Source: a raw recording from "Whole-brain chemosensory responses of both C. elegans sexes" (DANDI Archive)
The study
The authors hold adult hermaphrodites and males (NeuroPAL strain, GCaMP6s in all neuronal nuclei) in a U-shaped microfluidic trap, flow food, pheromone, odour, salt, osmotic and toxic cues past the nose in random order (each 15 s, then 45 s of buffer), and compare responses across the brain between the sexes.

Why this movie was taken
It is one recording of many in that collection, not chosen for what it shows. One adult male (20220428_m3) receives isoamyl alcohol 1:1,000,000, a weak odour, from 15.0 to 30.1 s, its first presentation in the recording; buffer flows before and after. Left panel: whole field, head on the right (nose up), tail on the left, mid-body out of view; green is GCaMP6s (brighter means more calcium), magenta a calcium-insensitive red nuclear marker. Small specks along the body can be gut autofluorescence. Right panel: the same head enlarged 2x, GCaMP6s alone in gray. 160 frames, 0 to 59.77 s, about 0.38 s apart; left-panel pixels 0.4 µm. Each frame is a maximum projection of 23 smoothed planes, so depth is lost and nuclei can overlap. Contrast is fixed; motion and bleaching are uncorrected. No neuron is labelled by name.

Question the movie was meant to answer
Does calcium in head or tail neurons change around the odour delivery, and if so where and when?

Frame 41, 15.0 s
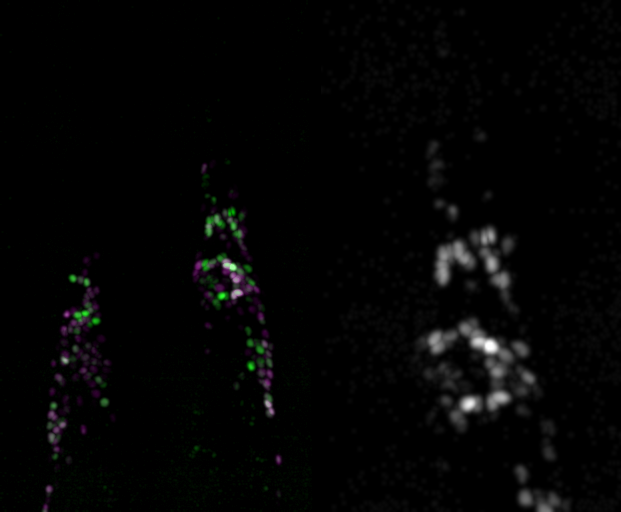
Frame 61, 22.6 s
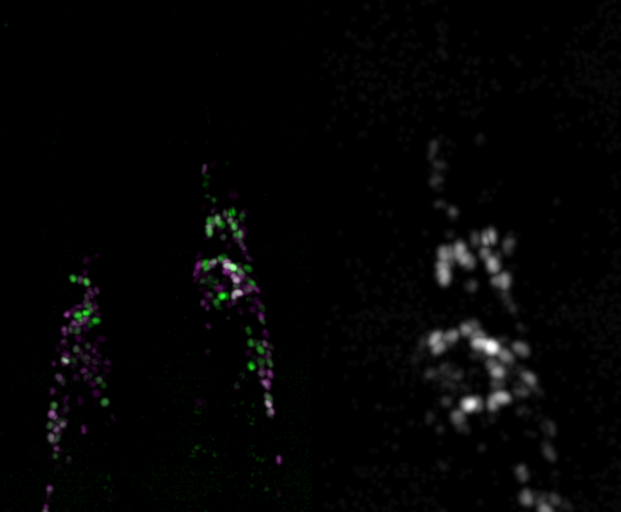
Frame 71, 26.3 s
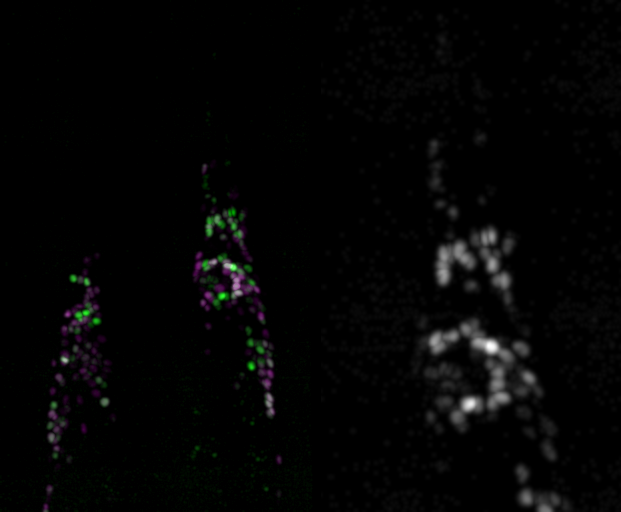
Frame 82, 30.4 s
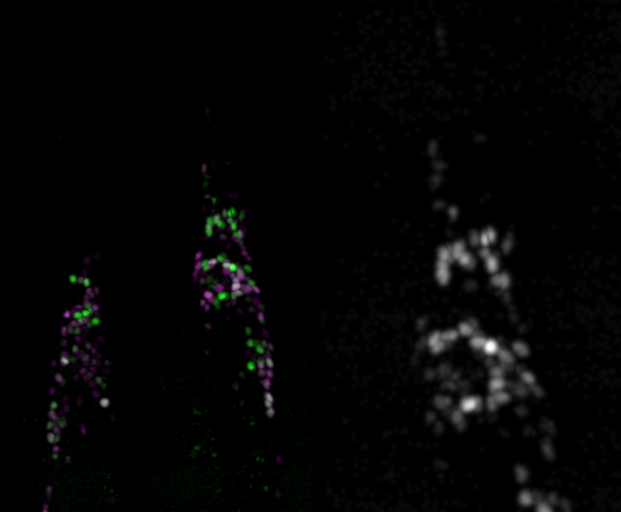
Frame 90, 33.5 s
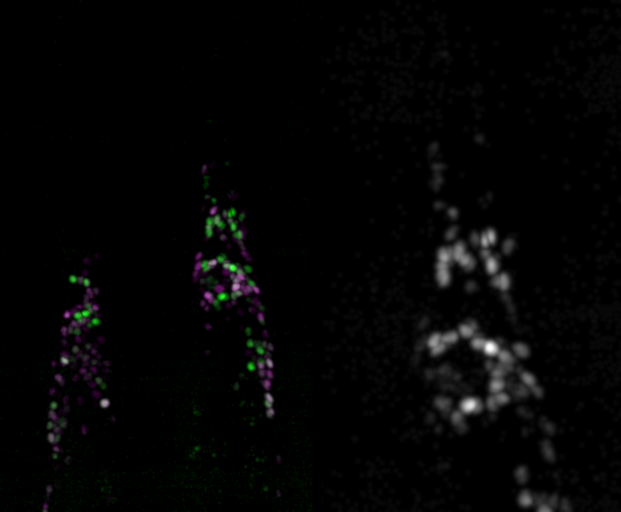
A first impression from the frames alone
One anterior head nucleus stays about a fifth dimmer for the whole odour window and recovers when it ends. Seen: GCaMP6s falls about 20 percent by the second frame after odour onset, stays low until 30.1 s, and is back slightly above baseline by 31.2 s. The slow depth cycle passes through the middle of this window (from about 22.5 s) without disturbing it, and the faint red marker does not fall. Established: AWC, the main isoamyl alcohol sensor, lies behind the nerve ring. The anterior ganglion holds labial, cephalic and gas-sensing cells such as BAG. Inference: the signal could be an odour-inhibited non-AWC neuron, a neuron sensing flow or dissolved gas that differs between reservoirs, or a small tilt of the nose held by altered flow. It is the only sustained stimulus-shaped signal in this animal.

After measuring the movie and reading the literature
Neuron dims during odour; worm shifts too
One head neuron of one male worm looks about a fifth dimmer while a weak odour flows past, but the worm's head and tail also shift by about a tenth of a micrometre for the same 15 seconds, so movement is the likelier cause, although a real calcium response is not excluded.

The dimming is real as a picture: one inner nucleus of the front pair, in one male and one delivery, loses about 18-19% of its GCaMP6s during the odour and recovers (z 5.8, the highest of 56 nuclei). What it means cannot be decided here, because depth was projected away and neither a buffer-to-buffer switch nor the animal's other stimuli are available.

The strongest finding beside it is movement. With the delivery, 31 of 33 head and 19 of 23 tail nuclei step sideways at onset and back at the end, about 0.1 µm. At each switch there is also a one-frame kick the other way, and at each 8 of 56 nuclei flicker in GCaMP beyond two sham SD, more than the sham 95th percentile. The nucleus brightens in the onset kick before it dims, and at the end jumps from 0.76 to 1.21 in one frame, with its red marker kicking up too (z 3.2; onset z only 1.5). So its brightness is sensitive to movement at the switches, where GCaMP6s alone is unlikely to be that fast (established knowledge).

The sustained part is less certain. Over all frames the shift predicts brightness better than an odour box (squared error 0.254 against 0.413). Without the four kick frames the order reverses (0.224 against 0.199, or 0.172 for a box smoothed over 0.8 s), so the plateau fits a calcium-like signal at least as well. The shift beats the box in only 26 of 56 nuclei. Within the plateau brightness and shift do not covary. Red rises while GCaMP falls, although red is very faint. The outer partner dims by 10% without a kick, and most nuclei shift without dimming.

I still favour movement, about 0.72: a delivery-locked disturbance is shown, the nucleus responds to it, and planes 1.5 µm apart in a maximum projection can turn a small depth or tilt change into lasting dimming. That step is inferred. A neuronal response to odour or to flow, pressure or gas keeps about 0.22 together.

Other movies: head nuclei show the window-locked shift clearly in 2 of 5 (117 of 141 with strong isoamyl alcohol, 61 of 67 with salt), the tail in none, so I claim a whole-field shift for this movie only. No nucleus in them is as window-shaped.

Nearest opened paper: Creamer et al. on motion artefacts in two-channel worm imaging. Published isoamyl alcohol inhibition concerns AWC. What is left as new is a delivery-locked example of unproven cause. The source paper could not be read. Integrating the nucleus in the unprojected volumes, and comparing buffer switches in this animal, would settle it.

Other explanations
(1) Neuronal calcium fall caused by flow, pressure or dissolved gas, with motion adding the kicks: about 0.12. For: the field is mechanically disturbed, red does not fall, and the smoothed box fits best without kick frames. Against: red kicks and the one-frame jump at the end; untested by a buffer switch.
(2) Odour-evoked fall in a non-AWC anterior neuron, with motion adding the kicks: about 0.10. For: the same. Against: the same, and mechanical disturbance is present at both switches.
(3) Overlap with neighbours in the projection without any depth change: about 0.05. For: crowded, red too faint to be this cell's alone. Against: the five-Gaussian fit separates the pair and still finds the fall.
(4) Noise, bleaching, duplicated frames: about 0.01. Against: z 5.8, full recovery, no duplicates.

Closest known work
Nearest: PMC9518861 (opened, passages), Creamer et al., motion-induced fluorescence artefacts in two-channel C. elegans imaging. Same: motion imitates activity. Differs: its correction assumes that red and green share the artefact, and here they move oppositely in the plateau. Left as new: only an example locked to stimulus delivery, cause unproven.
PMC9958070 (opened, passages): chip protocol switching stimulus by pressure, warning that slight out-of-focus movement is detrimental. Differs: tail neurons, sedated worms, no stimulus-shaped artefact shown in the passages read.
PMC6894930 (opened, passages): AWC inhibited by 0.9-90 µM isoamyl alcohol, AWA activated, ASK not inhibited, with buffer-pulse controls. Differs: identified amphid neurons, not this anterior nucleus.
PMC8600271 (search result only): isoamyl alcohol currents in AWC and AWB.

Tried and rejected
Changed from my first version: I had said the odour term vanishes beside the shift and that the shift accounts for the dimming. That held only with the kick frames included and fails without four of them. I had also spoken of the chip moving generally; the tail shares the shift in this movie but in 0 of 5 others.
Rejected: pure lateral misregistration (dimming survives registration and fits); bleaching (recovery); duplicate frames.
Negative or weak: high-passed brightness against x jitter away from edges r = -0.04; plateau r = 0.01; front-to-back gradient 0.76 overall and 0.92 at onset, but -0.68 at the end, inside the sham range (95th percentile 0.75), with 10 nuclei, so not relied on. The kicks are not unique: this nucleus ranks 4th of 56 at frame 42 and 1st at frame 82 in GCaMP. The tracker recovered a known synthetic shift. A first registration attempt failed on a library argument.

